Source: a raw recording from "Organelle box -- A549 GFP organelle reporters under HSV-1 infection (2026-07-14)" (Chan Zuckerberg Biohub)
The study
Live A549 human lung adenocarcinoma cells, each well carrying one GFP-tagged organelle marker, were left uninfected or infected with mCherry-tagged herpes simplex virus 1 (MOI 3) and imaged every 3 h on a spinning-disk confocal.

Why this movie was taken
It is one field of an uninfected control well (B2), one of 18 control and 32 infected fields for this marker, not chosen for what it shows. Top left: GFP, labelled EDC4 (P-bodies); the name is doubtful, as the pattern matches ATG101 (autophagosome formation sites) on other plates and two lines may have been swapped. Top right: label-free phase, one plane. Bottom left: virus mCherry, which would fill infected cells, one plane; no virus was added here. Bottom right: Hoechst (DNA), one plane. Seven frames, 0 to 18 h, timed from when virus was added to the infected wells; 0.351 µm per pixel. GFP is a maximum projection that may miss part of the cells' depth. Fluorescence is shown with gamma 0.7 and fixed contrast; bright parts may saturate. Bleaching, drift and focus are uncorrected. Cells can move, divide or detach unseen between frames.

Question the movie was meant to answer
How do the GFP marker's pattern, the cells and their nuclei look over 18 h without virus, as a baseline for the infected wells?

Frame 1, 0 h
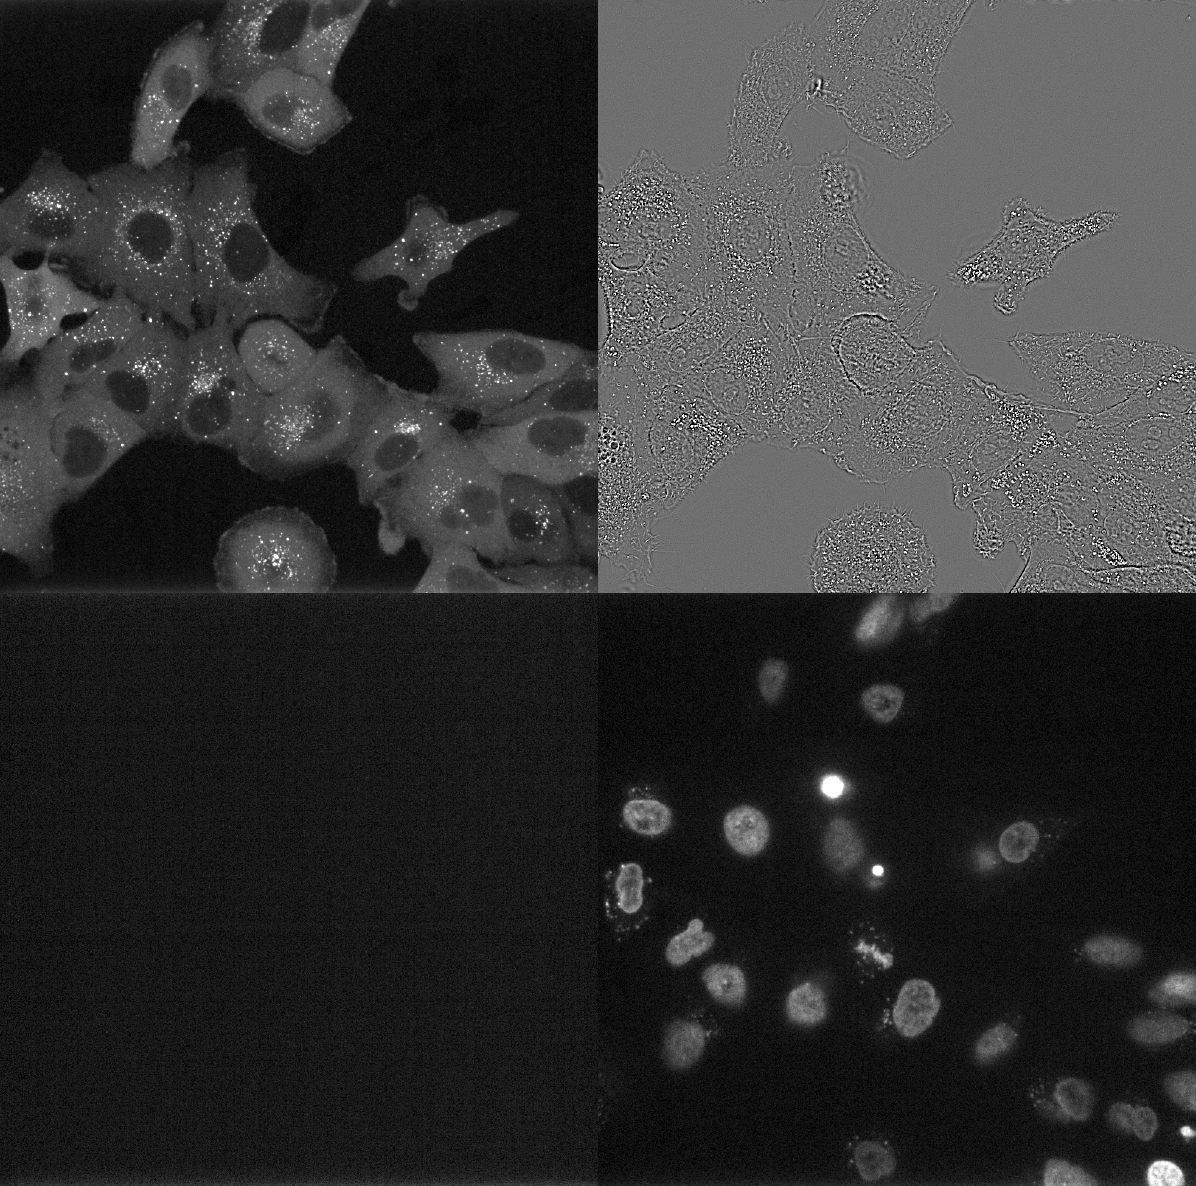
These A549 lung carcinoma cells carry a GFP-tagged protein that divides between a soluble cytoplasmic pool and small assemblies. If it is EDC4, the puncta are P-bodies, condensates where untranslated mRNAs meet decapping factors. If it is ATG101, they are sites where the ULK1 complex gathers to start autophagosomes. Both can change with stress and the cell cycle, so this uninfected well measures how much they drift before any change is credited to HSV-1.

The cells look mostly healthy, spread in cohesive islands with free edges and room to migrate. Interphase nuclei exclude most of the GFP. Many cells hold dozens of puncta, often crowded on one side of the nucleus; that resembles organelles gathered near the centrosome and Golgi more than scattered P-bodies, but cannot settle the marker's identity. Nuclear shape already varies: one cell has a smaller accessory nucleus beside its main one, and another nucleus is constricted in the middle.

One rounded cell in the central island is in mitosis, its chromosomes condensed into an irregular plate; it keeps dozens of puncta, a few of them bright, crowded around the chromosomes. A very bright but full-sized nucleus at the lower edge may be condensing for division. Small, intense Hoechst bodies are probably pyknotic nuclei or fragments of dead cells, so some death predates the movie. Hoechst specks around several nuclei may be dye in lysosomes or cytoplasmic DNA. No mCherry is detectable, as expected without virus.

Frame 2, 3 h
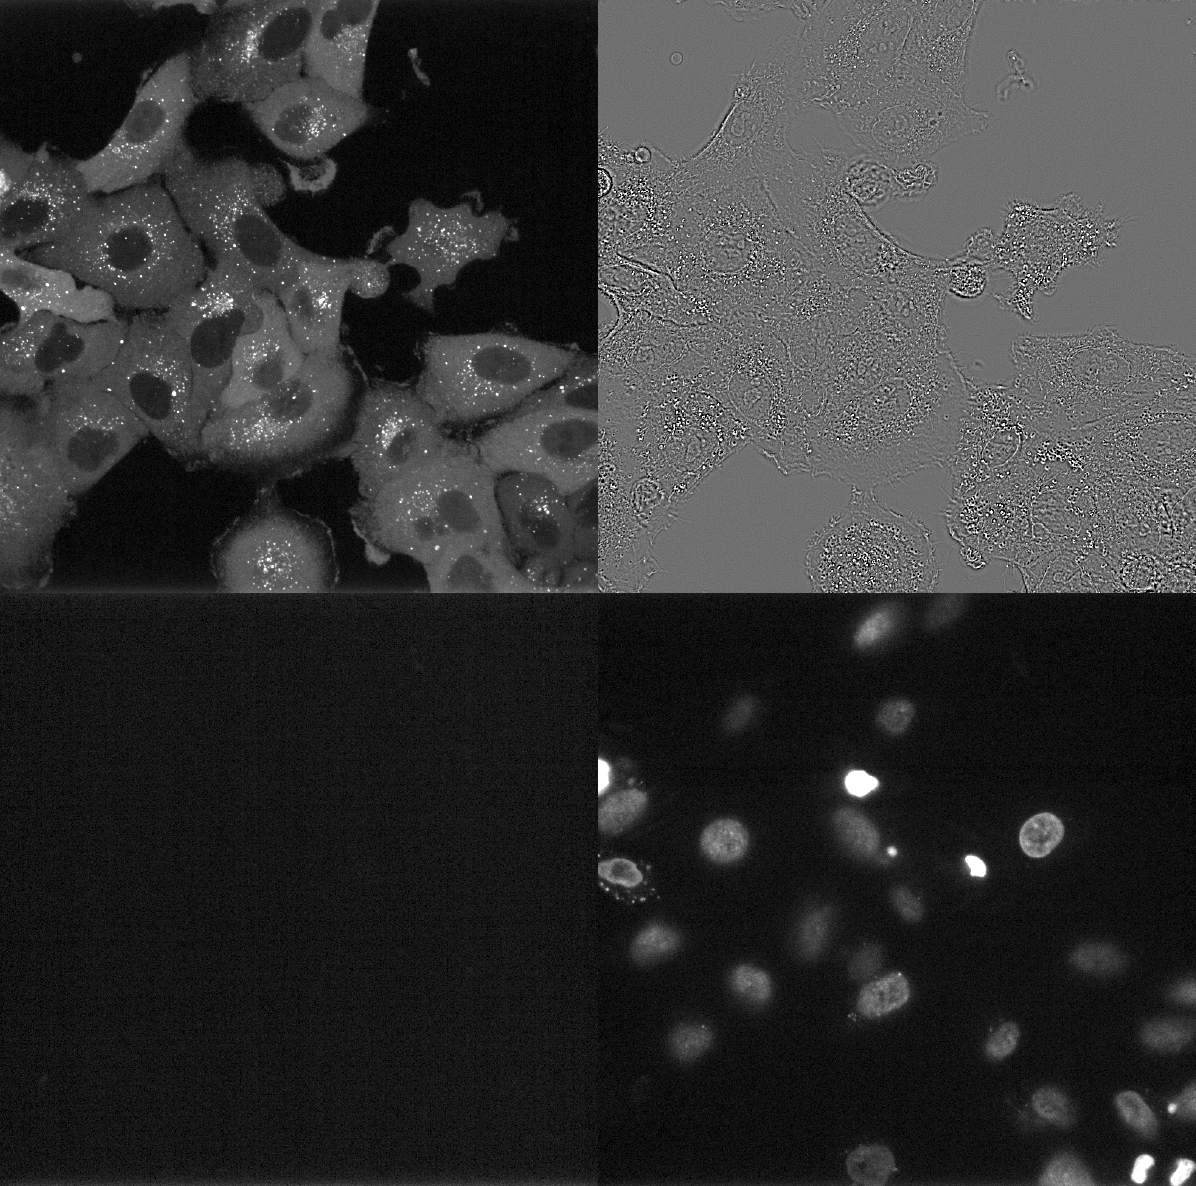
The rounded mitotic cell in the central island has probably finished dividing. Its chromosome plate is gone, and two small, dim interphase nuclei lie nearby, their cells still close together. Both cells contain GFP puncta, and one has a bright group beside its nucleus. The assemblies therefore either passed through mitosis or re-formed after it, as either candidate marker could; the split itself was missed.

A second division is caught at the lower edge. The very bright nucleus there has been replaced by two compact, dumbbell-shaped DNA masses lying roughly parallel and about 13 µm apart, as in late anaphase or telophase; paired dying cells are a less likely reading.

The islands keep migrating. The isolated cell has replaced its slender arms with a broad, ruffled front, probably through actin-driven lamellipodia, and the rounded cell below now touches the central island. Puncta shift within cells without a shared rise or fall, so this is ordinary variability so far.

More intensely condensed DNA bodies are present, several matching rounded, vesicular remains, so background death continues; some corpses may have drifted in. A small body still sits beside the same nucleus after that cell moved, suggesting it is attached or engulfed. mCherry remains absent.

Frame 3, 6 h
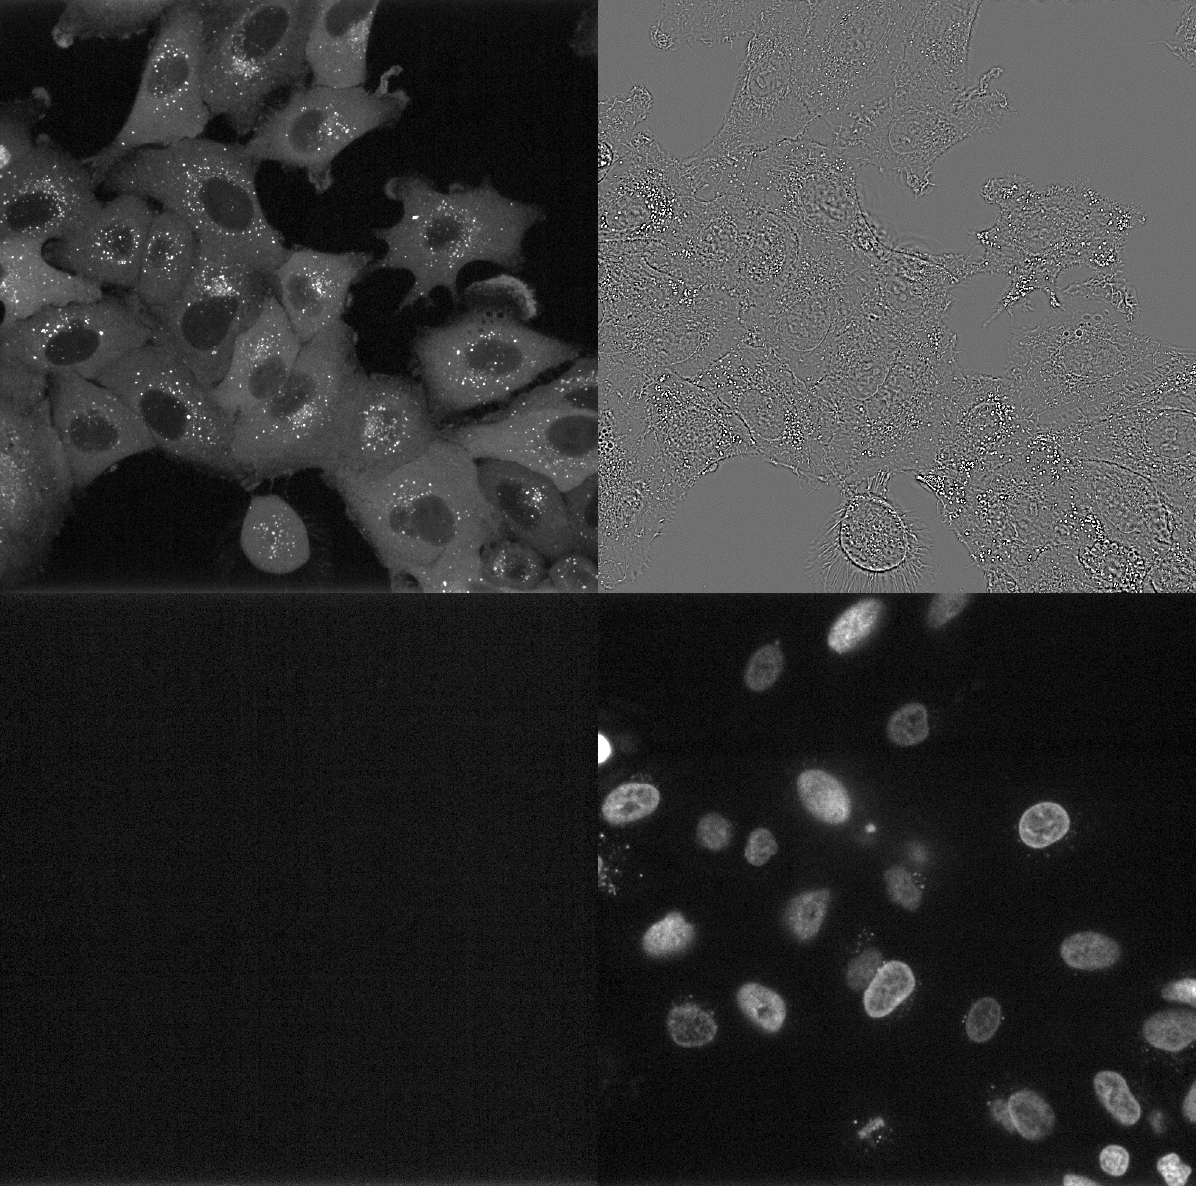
Proliferation dominates this interval. In the central-left island, a cell with a large round nucleus has given way to two adjoining smaller cells with small nuclei, almost certainly its daughters, and both carry puncta. At the lower edge, the two compact DNA masses have opened into small nuclei in puncta-bearing cells, so that division has finished too.

Below the island, the spread cell has rounded into mitosis: its chromosomes form a compact plate, retraction fibres still tether it to the substrate, and GFP no longer outlines a nucleus, consistent with envelope breakdown. It keeps about 50 detectable puncta against about 64 at 3 h, but its bright ones have roughly halved. Assemblies can thus persist through mitosis while losing protein or size. P-bodies were seen to disassemble around envelope breakdown in other cells (PMC3534667), and autophagy initiation is also reported to stop (PMC7138195), so identity stays open.

One pyknotic body has gone, probably detached. Another may have been carried back with the island edge, because a blurred DNA body and vesicular remains now lie over a small cell there. One island-edge cell has extended a ruffled lamellipodium with GFP-excluding vacuoles behind it, possibly macropinosomes. Nuclei look sharper, probably from focus. mCherry remains absent.

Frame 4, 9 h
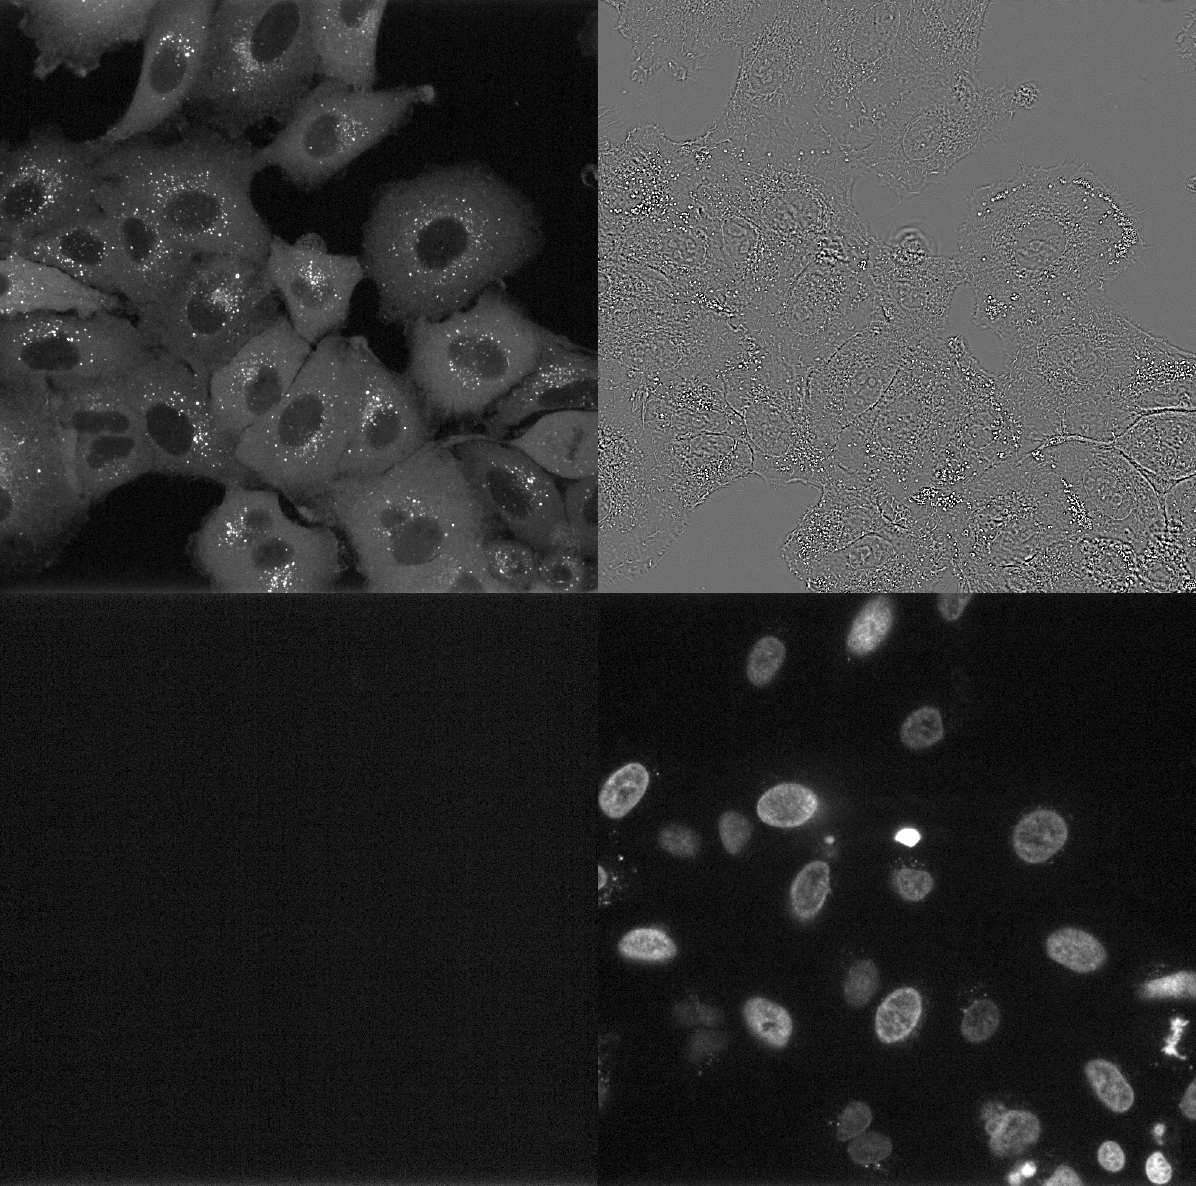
Proliferation continues. The mitotic cell below the central island has divided and respread, leaving two nuclei close together and puncta clustered mainly on their outer, opposite sides. That polarity probably follows the daughters' centrosomes and membranes being rebuilt on those sides, though it doesn't identify the marker. At the left island's edge, one nucleus has become two flattened, parallel nuclei with faint puncta on their outer sides. In phase a continuous line, probably a cell border, runs between them, so these are most likely two new daughters with unusually shaped nuclei.

Near the right edge, another cell has entered mitosis, with condensed chromosomes and no GFP nuclear outline. It has about 30 detectable puncta against about 66 at 6 h, and almost no bright ones, a stronger loss than in the mitotic cell at 6 h. Assemblies may therefore shrink to different degrees around division. The flattened pair's faintness says less, because their mother's puncta were already dim.

The formerly isolated cell has exchanged its spikes for a broad, nearly circular lamella and reached its neighbours. A pyknotic body now sits over a small cell, probably the faint blur seen there earlier; new bright fragments lie at the lower edge. The small lower-edge daughters stay rounded but keep intact nuclei and puncta. mCherry remains absent.

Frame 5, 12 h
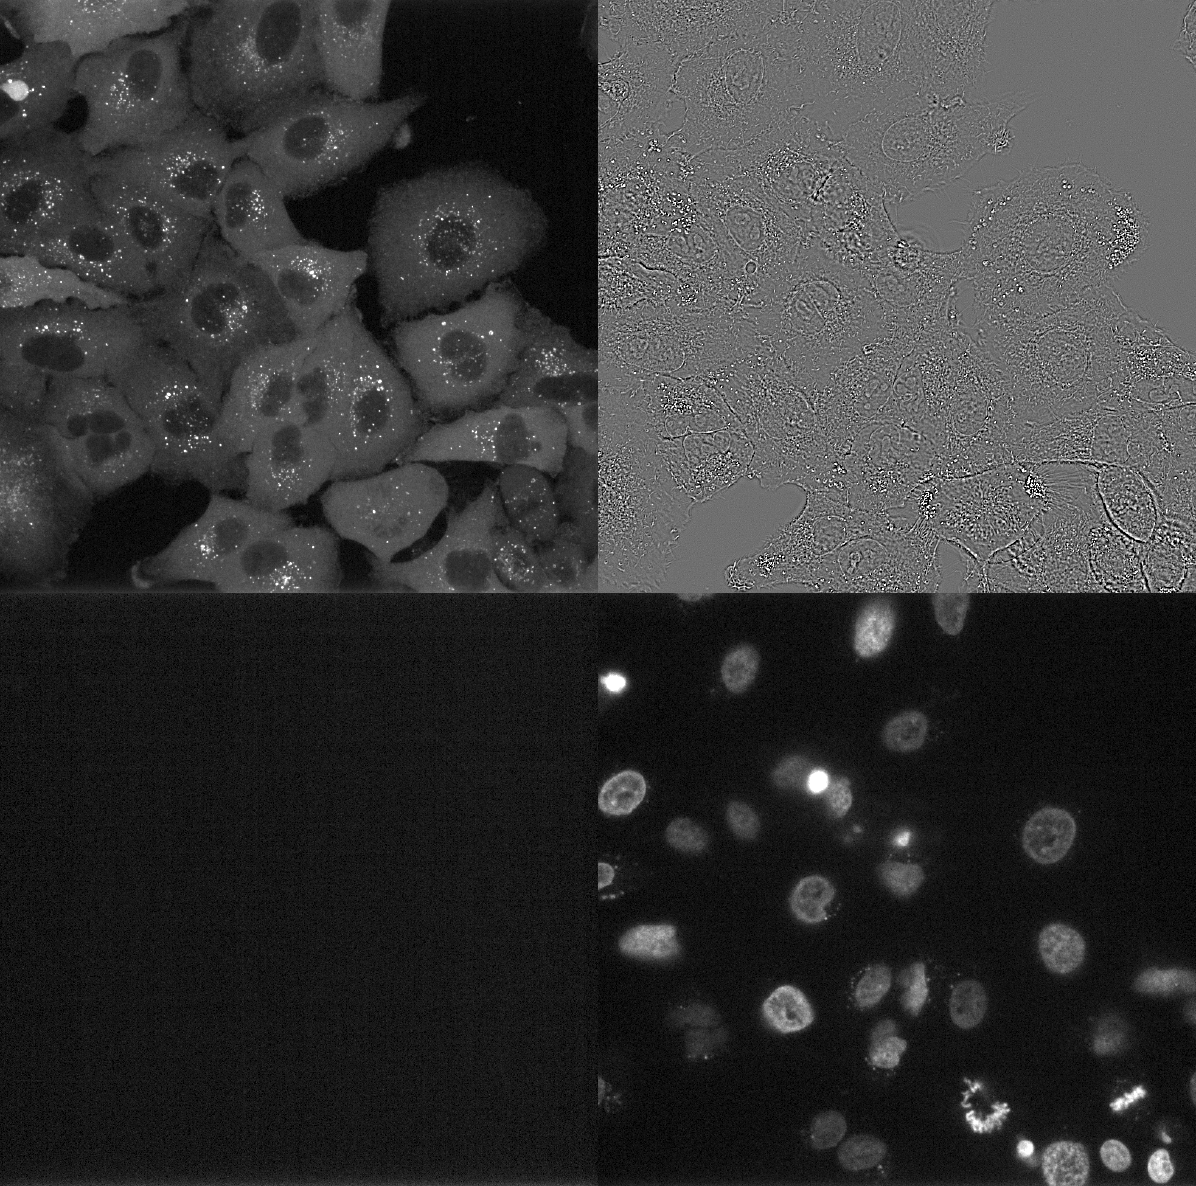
Proliferation still dominates. In the central-left island, one large nucleus has been replaced by two smaller ones in adjacent, puncta-rich cells, probably daughters. A division also probably added a nucleus to the crowded central group.

Two cells are now in mitosis near the lower right. One has an irregular, open arc of chromosomes, as in prometaphase, and is probably the cell with a main and an accessory nucleus seen until 9 h. The other has a compact plate. It is probably a neighbour newly entering mitosis, because the 9 h mitotic cell appears already divided, its place taken by an interphase cell rich in puncta. Both keep detectable puncta but only about half the bright ones they had at 9 h, supporting a partial, variable reduction in mitosis.

The flattened nuclei at the left are each becoming lobed. The line between them persists in phase, and each has its own organelle-rich cytoplasm and puncta on its outer side, so they belong most likely to two daughters with misshapen nuclei, perhaps after uneven chromosome segregation, rather than to one multinucleate cell.

New pyknotic bodies, one with intense GFP, show continuing death or arriving debris. mCherry remains absent.

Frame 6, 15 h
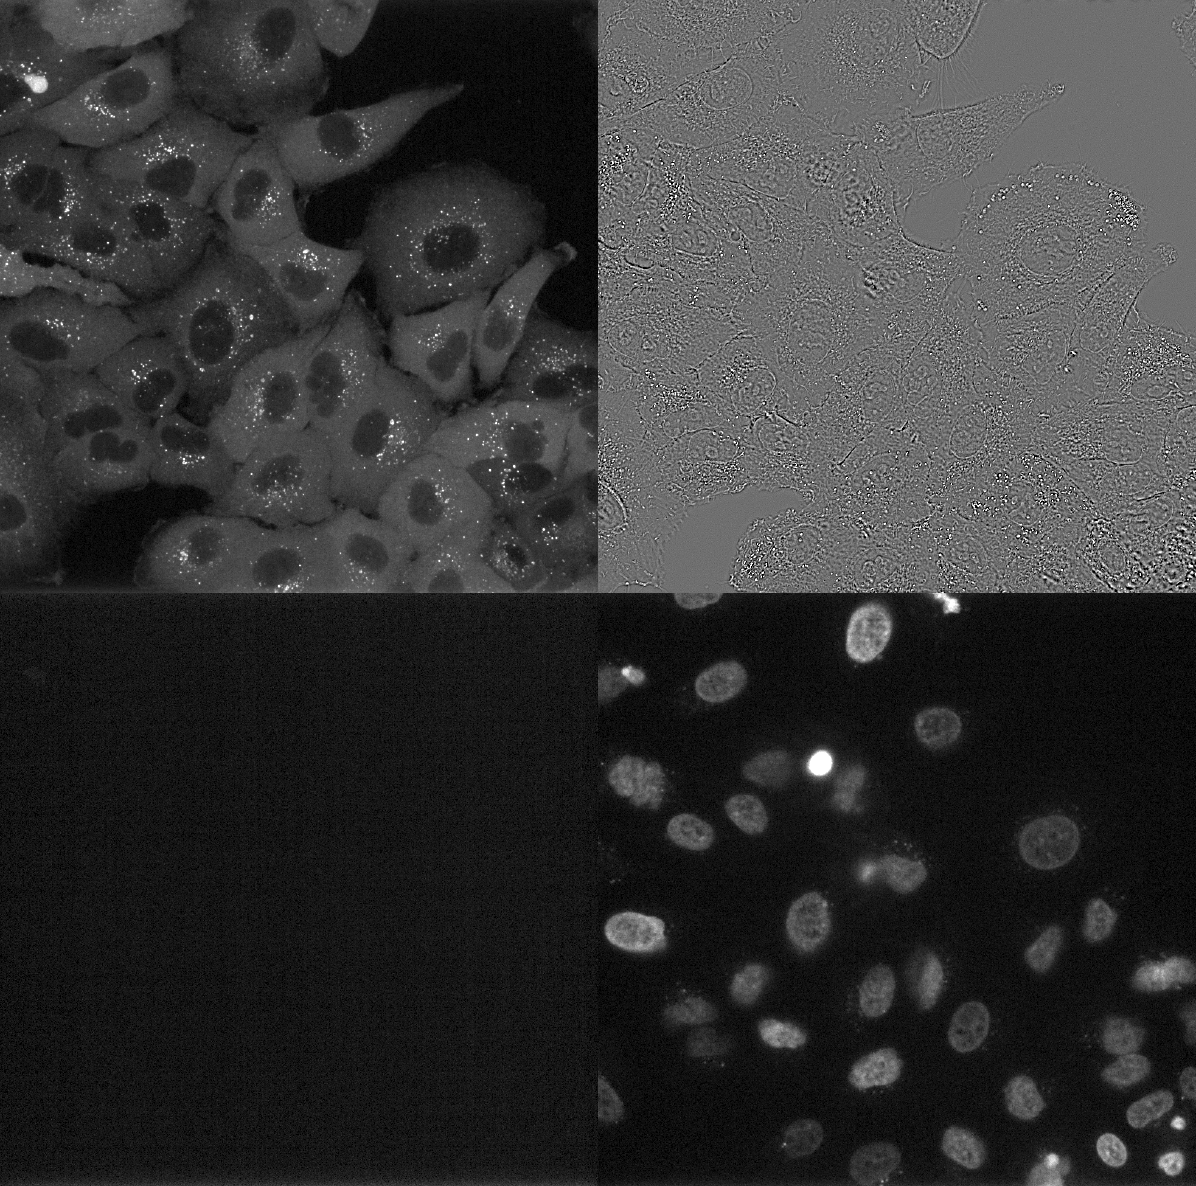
About five divisions probably finished in this interval, and their daughters are already spreading. Both mitotic cells near the lower right have given way to pairs of interphase nuclei. The cell with the open chromosome arc seems to have yielded two smooth nuclei in flat, puncta-bearing cells, so its accessory nucleus did not prevent a clean-looking division. Single nuclei in the central-left island and beside the large circular cell have also become pairs; one daughter of the latter is elongated, with a long process.

The fifth is at the left, where one smooth nucleus has become two, pressed together. A seam of GFP-bearing cytoplasm and a line in phase run between them, and puncta lie on their outer, opposite sides, as in the newly divided pair at 9 h.

At the upper edge, another cell has rounded into mitosis, with condensed chromosomes and retraction fibres. The part in view has only a few faint puncta, but that cell had few bright ones at 12 h, so it adds little to the case for loss in mitosis.

The GFP-bright corpse has lost much of its Hoechst signal, probably through DNA breakdown or a focus change; a barely visible mCherry-channel smudge there is probably autofluorescence or bleed-through. Living cells remain mCherry-negative.

